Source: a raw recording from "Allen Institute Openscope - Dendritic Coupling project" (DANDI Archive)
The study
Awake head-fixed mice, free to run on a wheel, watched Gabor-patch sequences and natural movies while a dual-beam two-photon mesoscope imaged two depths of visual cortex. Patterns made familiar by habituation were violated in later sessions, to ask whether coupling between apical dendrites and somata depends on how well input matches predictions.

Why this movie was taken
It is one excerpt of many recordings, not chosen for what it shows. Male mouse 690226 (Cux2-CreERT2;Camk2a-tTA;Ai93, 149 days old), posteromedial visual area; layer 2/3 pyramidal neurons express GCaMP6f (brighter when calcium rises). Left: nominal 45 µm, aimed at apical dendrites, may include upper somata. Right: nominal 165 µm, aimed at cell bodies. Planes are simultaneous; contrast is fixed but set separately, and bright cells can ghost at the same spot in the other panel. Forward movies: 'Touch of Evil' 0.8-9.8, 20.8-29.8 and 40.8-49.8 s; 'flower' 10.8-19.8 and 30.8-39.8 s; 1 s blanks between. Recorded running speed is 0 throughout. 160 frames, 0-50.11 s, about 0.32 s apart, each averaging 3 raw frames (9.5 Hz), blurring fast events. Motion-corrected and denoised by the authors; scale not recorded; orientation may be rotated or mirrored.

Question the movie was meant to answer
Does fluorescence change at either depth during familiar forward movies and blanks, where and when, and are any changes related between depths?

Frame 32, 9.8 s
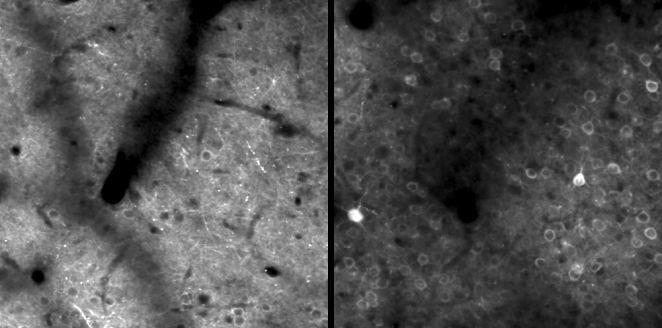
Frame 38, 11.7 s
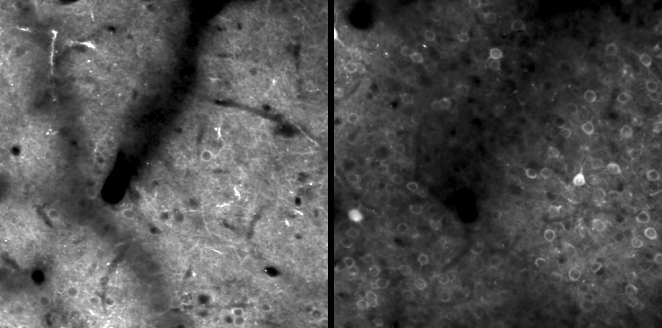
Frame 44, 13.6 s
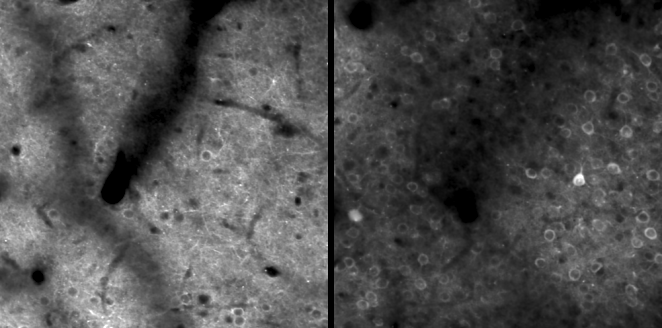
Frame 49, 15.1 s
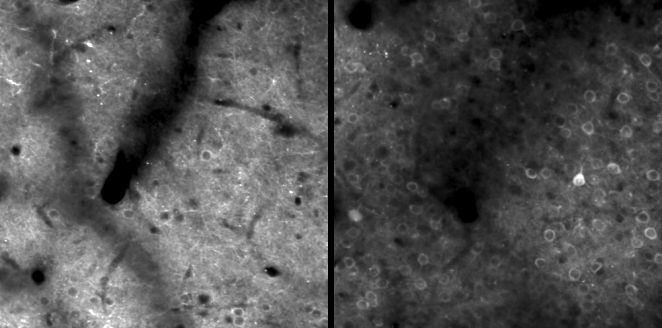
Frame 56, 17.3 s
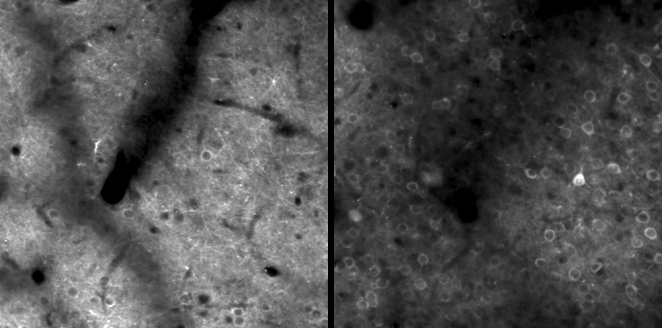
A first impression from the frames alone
A movie-locked group of upper branches looks stronger at the third showing. Seen: the fork flares at 8.2-8.5, 28.0-28.4 and 48.2-48.5 s. A branch beside the large vessel is visible at 28.4 and 48.5 s but not evident at 8.5 s, and the fork looks brightest at 48.5 s. No deep soma is a consistent partner. Inference: common visual drive recruits several branches, and recruitment may grow with repetition or state. Three showings and coarse sampling cannot separate growth from noise.

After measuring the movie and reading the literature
One upper branch marks one film moment
In one mouse's visual cortex, one forked upper branch lit at nearly the same moment of a familiar film clip in 5 of 6 showings across two sessions six days apart; its seemingly stronger third flash is mostly later, sharper timing, though a modest rise in size cannot be excluded.

The boldest claim kept is narrow: one forked branch in the 45 µm plane of one mouse lit at about the same moment of 'Touch of Evil' in 5 of 6 showings, 3 of 3 in this movie and 2 of 3 six days earlier. It did not respond in the other clips, 'flower' here and 'flower' and 'worms' earlier, or in one 50 s blank/Gabor clip. The tests that would settle cause could not be run: no raw-rate traces, no pupil or gaze, no further showings, no branch traced to its soma. Common visual drive is inference.

The first reader's trend is visible but not established. Peak dF/F after excluding a deep soma is 0.29, 0.32, 0.44, while integrated area is 0.243, 0.266, 0.256. Onset differs between showings by up to 0.3 s in the fork and in a second branch alike, and allowing for this improves the fit decisively. The latest event falls mostly into one displayed frame; bin position alone can change the peak of equal events by a factor of 1.4-1.7, and 1.54 is seen.

Several measurements point the other way. The fit slightly prefers unequal amplitudes, with the third about 20% above the first. Uncorrected area is about 10% higher at the third. Active pixels at that moment rise 208, 332, 390, although in only 1 of 9 time bins and not for the film as a whole. Showings 1 and 3 share a sampling phase, so genuine jitter is needed. Six days earlier the same fork gave 0.246, 0.043, 0.161: neither growing nor constant.

The group is looser than described. The vessel branch is nearly absent at showing 1 and falls from 2 to 3; 3 of 4 other companions are lower at 3 than at 1. Six days earlier only the fork repeated clearly among four regions measured.

Could the processing have made this? The authors' denoising and the averaging of three raw frames can reshape peaks and timing, and probably make much of the taller third flash; they would not place events at the same film moment in two sessions. Crosstalk from a deep soma that fires only at showing 3 adds about 5-10%, if the leak is linear; soma-only pixels were brighter than predicted. Local depth appears stable. The 50 s excerpt limits this to three showings per session.

The nearest paper opened, PMC8397750, already reports precisely timed movie episodes with variable gain over weeks in V1 cells. What remains new is one example in a shallow PM branch.

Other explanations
1. Growing gain with repetition: about 15%. For: fork peak, kernel amplitude (+20%), upper V and the 7-8 s index are highest at showing 3. Against: soma-excluded area flat; 3 of 4 companion branches are lower at 3 than at 1; vessel branch falls from 2 to 3; 1 of 9 bins monotonic; no growth at 143 d (0 of 1).

2. Changing recruitment by state (arousal, gaze), for the vessel-side pair: about 50%, overlapping the main explanation. For: nearly absent in 1 of 3 showings; the fork itself skips 1 of 3 at 143 d. Against: nothing measured; no pupil data, running 0 throughout, n = 3.

3. Crosstalk from the deep soma under the fork: a contributor. Calibrated at 14.2-14.5 s with the fork dark, the leak predicts 263 of 2577 raw units in overlapping pixels and 106 of 1884 outside at frame 155, about 5-10%. Against that small value: in soma-only pixels 153 was predicted and 560 seen, so either fork glow spreads or the leak is not linear.

4. Soma-dendrite coupling at showing 3: under 10%. The soma coincides with the fork in 1 of 3 events and fires once without it (14.2 s). It is probably not the parent; untested.

5. Z drift or bleaching: about 3%. Local image correlations 0.98 or more and fork baseline 3858, 3909, 3827; a small tilt below this sensitivity is not excluded.

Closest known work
NEAREST, PMC8397750 (opened by keyword; Xia 2021): V1 L2/3 neurons respond to a repeated natural movie with sparse episodes precise in time across weeks, unstable gain, and largely stochastic trial variation within a session. Same: fixed movie time, variable size, persistence over days. Differs: V1 cells, 30 trials per session. Left as new: only the example itself, one shallow branch in PM.

PMC8397766 (opened by keyword; Marks and Goard 2021): V1 movie responses drift, gaining and losing response peaks over weeks. Same: natural movie, chronic imaging. Differs: V1, not shallow PM branches.

PMC10860604 (opened by keyword): distal apical responses to Gabor violations evolve within and across sessions. Same: apical level, two-photon. Differs: Gabors, V1, population averages.

PMC10192216 (opened by keyword): the dataset for that study, same mouse line; V1, somata or distal apical dendrites.

PMC6974354 (not opened, abstract only): widespread correlated tuft events coupled to soma in L5 V1. Same: branches lighting together. Differs: L5, traced cells.

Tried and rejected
Peak as a measure of strength: it depends on where a brief event falls in the 0.315 s bin. Equal onset at all showings: rejected by BIC. Strictly equal amplitude: slightly disfavoured, so 'no growth' is not claimed. Automatic segment counting: 213 fragments, output truncated, not used; its lost depth check was rerun. First registration call failed, rerun. Parent soma: best deep-plane correlation with the fork 0.67, no deep cell body seen lighting at all three events. The circular-shift rank (1 of 160) uses one autocorrelated trace with two events, and its window was set after the responses had been seen; supportive only. Cross-animal index: uninformative about this branch.

